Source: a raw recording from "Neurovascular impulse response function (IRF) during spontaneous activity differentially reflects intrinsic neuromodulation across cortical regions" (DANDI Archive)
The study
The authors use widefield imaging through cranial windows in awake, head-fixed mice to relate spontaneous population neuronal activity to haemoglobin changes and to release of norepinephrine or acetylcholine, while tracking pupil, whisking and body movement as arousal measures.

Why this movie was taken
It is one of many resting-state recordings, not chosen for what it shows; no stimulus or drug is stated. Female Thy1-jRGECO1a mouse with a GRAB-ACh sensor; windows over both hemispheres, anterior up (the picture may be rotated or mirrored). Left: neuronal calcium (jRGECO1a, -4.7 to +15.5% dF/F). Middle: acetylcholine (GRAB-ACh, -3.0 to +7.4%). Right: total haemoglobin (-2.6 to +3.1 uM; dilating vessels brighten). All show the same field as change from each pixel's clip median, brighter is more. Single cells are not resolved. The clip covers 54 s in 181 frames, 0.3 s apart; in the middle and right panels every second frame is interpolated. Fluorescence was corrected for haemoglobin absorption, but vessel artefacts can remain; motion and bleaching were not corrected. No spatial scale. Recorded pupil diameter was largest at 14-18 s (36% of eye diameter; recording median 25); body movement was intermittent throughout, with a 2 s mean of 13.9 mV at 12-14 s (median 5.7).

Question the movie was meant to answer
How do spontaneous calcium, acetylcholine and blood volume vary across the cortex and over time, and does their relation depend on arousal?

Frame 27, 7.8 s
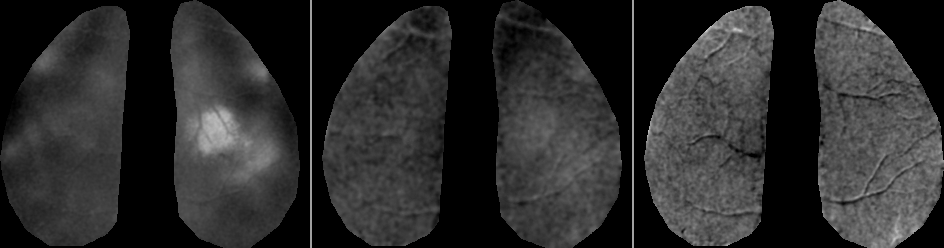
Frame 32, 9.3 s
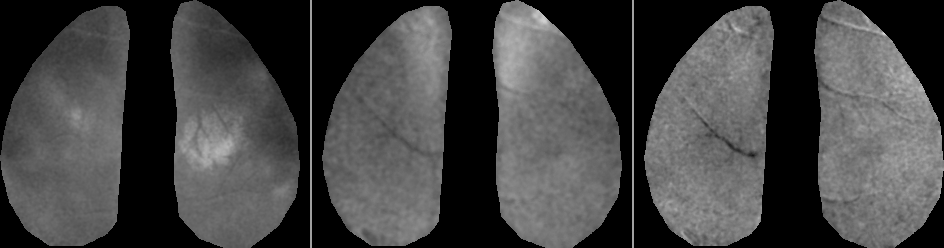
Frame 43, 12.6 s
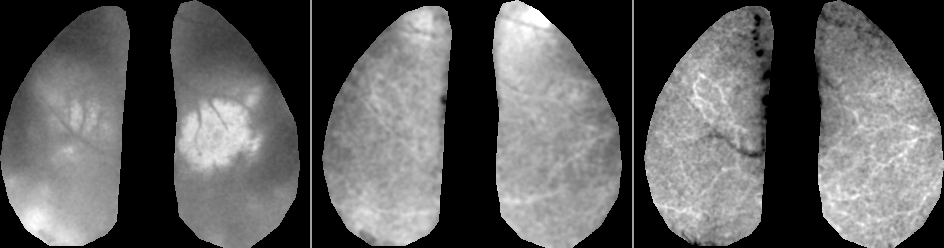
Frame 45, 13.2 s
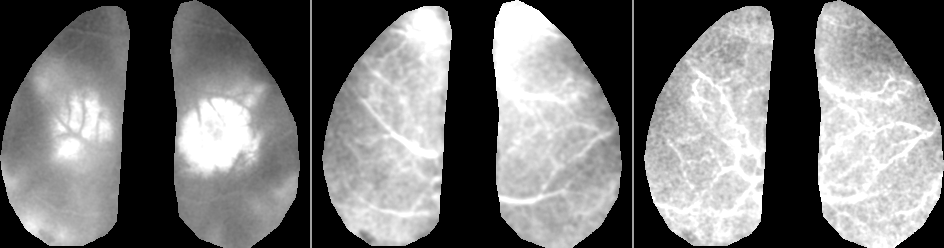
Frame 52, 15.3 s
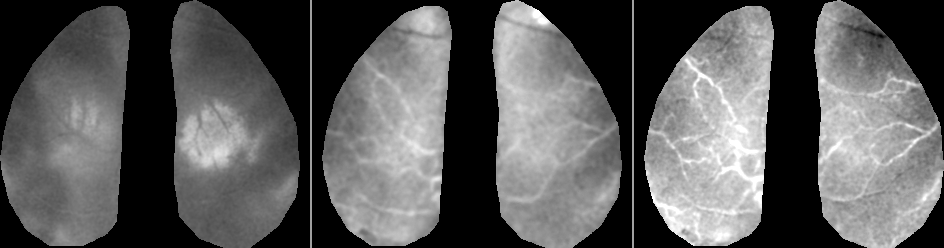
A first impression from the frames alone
Two-stage limb event: an anterior-weighted burst with low frontal acetylcholine, then a posterior-weighted burst with raised acetylcholine 1.2-1.5 s later. Seen: at 7.5-7.8 s and again at 52.8 s the anterior lobes of the dominant patch fire most strongly, while frontal calcium and frontal acetylcholine are low. At 9.3 s and 54.0 s the same patch fires again, now strongest at its posterior border, with acetylcholine raised broadly and frontally. Posterior-weighted firing at 25.8-26.1 s also comes with raised frontal acetylcholine. My notes treat the missing release at 52.8 s as one exception. The two matching pairs suggest two kinds of limb event, or a fixed order such as a limb or postural command followed by feedback and arousal. Inference: which limb subregion fires may say more about cholinergic recruitment than how hard the patch fires. There are only two clear pairs, and displacement or blood-volume change accompanies both first bursts, so chance and artefact remain possible.

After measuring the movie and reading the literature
Acetylcholine follows burst size, not clearly burst position
Twice in 54 s a patch of mouse sensorimotor cortex fired first without raised frontal acetylcholine and again 1.2-1.5 s later, further back and with raised acetylcholine, but that order was no commoner than chance, and across 124 bursts in five recordings burst size, not burst position, predicted acetylcholine.

Tests that went against the proposal, first. It needs an anterior-to-posterior order linked to acetylcholine more often than chance; that occurs in 2 of 13 close burst pairs here, against 1.8 expected, and in 0 of 15 in the same mouse's other session. It needs burst position to say more about acetylcholine than burst size; over 124 bursts in five movies of three mice, size predicts frontal acetylcholine (r=0.53) and position does not (r=-0.07; +0.07 after size, body movement and haemoglobin). Identifying the movement needs paw video, which is not available.

What is seen is real. In the large right sensorimotor patch the calcium centroid moved back 8-10 pixels between 7.8 and 9.3 s and between 52.8 and 54.0 s, and frontal acetylcholine was near -1.9% at both first bursts and raised at both second ones. But in the first pair acetylcholine had risen 0.6 s after the first burst, before the second, and the 52.8 s burst is clearly anterior only for tight patch definitions. Anterior bursts at 36.9 and 38.4 s come with raised acetylcholine, and posterior ones at 5.7 and 40.8 s do not.

The negative is not complete. In this clip all 3 low-acetylcholine bursts are anterior, and position correlates with the change in acetylcholine (rho 0.58, p=0.003); the second does not repeat in the mouse's other session (-0.05). Among small bursts of the two Thy1_207 movies the correlation is 0.27 (p=0.055), falling to 0.16 with covariates; these two movies had only about even power for an effect of 0.3. Low-acetylcholine bursts are more often anterior with the tight index (15 of 21 against 46 of 103, p=0.03) but not with the loose one (p=0.48), and the excess leans on a movie with a very small patch. Many tests were run.

Could processing have made it? Interpolation does not. Simple image shift does not: vessel shadows move at most about half a pixel. A displacement proxy nevertheless correlates with position (r=-0.60), and only corrected, median-subtracted maps were available, so an edge artefact stays possible. The largest bursts are display-clipped.

The simplest account, by inference, is that bursts of variable position accompany brief movements while a broad acetylcholine signal, scaling with burst size, rises and falls every few seconds. The nearest paper I opened, PMC10238096, already reports broad cholinergic activity at brief movements. What would be new, a modest link to limb subregion in one mouse, is unproven. The source paper could not be read; its record does not mention this.

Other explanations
1. Anterior limb bursts are a distinct kind with weak or late cholinergic recruitment, or a fixed command-then-feedback order (about 10%). For: 3/3 low-ACh bursts anterior here, the change correlation, and continuous zero-lag r=0.37 against a null of 0.22. Against: order not above chance; counterexamples; not significant at zero lag in the same mouse's other session (0.20 vs 0.24), where the only excess has ACh leading by 1.2-1.8 s.
2. Displacement or haemoglobin residue (about 10%). For: the displacement proxy correlates with the index and reverses in pair 2; Hb dips at 52.8 s. Against: vessel shadows move 0.2-0.5 px against an 8-10 px centroid shift; frontal ACh and Hb correlate 0.28; 36.9 s has an Hb dip (-0.89 uM at f123) with raised ACh. A residual edge artefact cannot be excluded without raw fluorescence.
3. Leakage of a cortex-wide anterior-posterior calcium gradient (about 5%). Burst correlation 0.15 (p=0.5) in main but 0.49 (p=0.01) in the other session.

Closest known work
Nearest: PMC10238096 (opened by passages): cholinergic axon activity rises sharply at whisker twitches and whisking bouts, broadly synchronised over dorsal cortex with some heterogeneity. Same: brief movements with broad cholinergic activity. Differs: axon calcium, whisker events, no limb-patch position. What is left as new is only the two paired events, which do not exceed chance.
PMC13251989 (opened by passages): photometry of GRAB-ACh in auditory, visual and prefrontal cortex; tracks spontaneous pupil and facial movement. Differs: no widefield calcium or limb events.
PMC11177117 (opened by passages): the same kind of imaging method, with jRGECO1a, GRAB-ACh3.0 and haemoglobin. Differs: no burst-position analysis in the passages read.
PMC10592480 (opened, keyword search only): no match for limb or posture.
PMC10661869 (Lohani et al.): not in the open collection; title only, an untested lead.

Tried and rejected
First pooled index (loose patch, size-regressed) gave r=-0.17, p=0.07, but it did not rank the 7.8 and 52.8 s bursts as anterior (+0.07 and +0.21), so its negative did not count; I replaced it by the tight index. Other outcomes under the loose index: index versus preceding ACh rho -0.53, p=0.008 in one Thy1_152 movie; pooled -0.26, p=0.004; shift in index versus shift in ACh over close pairs in main rho 0.56, p=0.07. Pixel-slope indices: all bursts rho -0.12 to -0.04, small bursts 0.19 to 0.33, none significant. Early two-ROI residual: change in ACh rho 0.57, p=0.006, partial -0.08. Many tests were run without multiplicity correction. An apparent match in the other session (14.7 to 15.3 s: index -0.39 then +0.29, ACh -2.13 then 0.05) is offset by 23.4 s (index +0.23, ACh -2.42). Burst size itself did not predict the sensor in the single-hemisphere movie (rho 0.09, p=0.72) nor in the norepinephrine movie (0.36, p=0.28).
Not possible: raw-frame registration, paw video, behaviour finer than 2 s bins. Patch boxes in other mice were placed by eye.

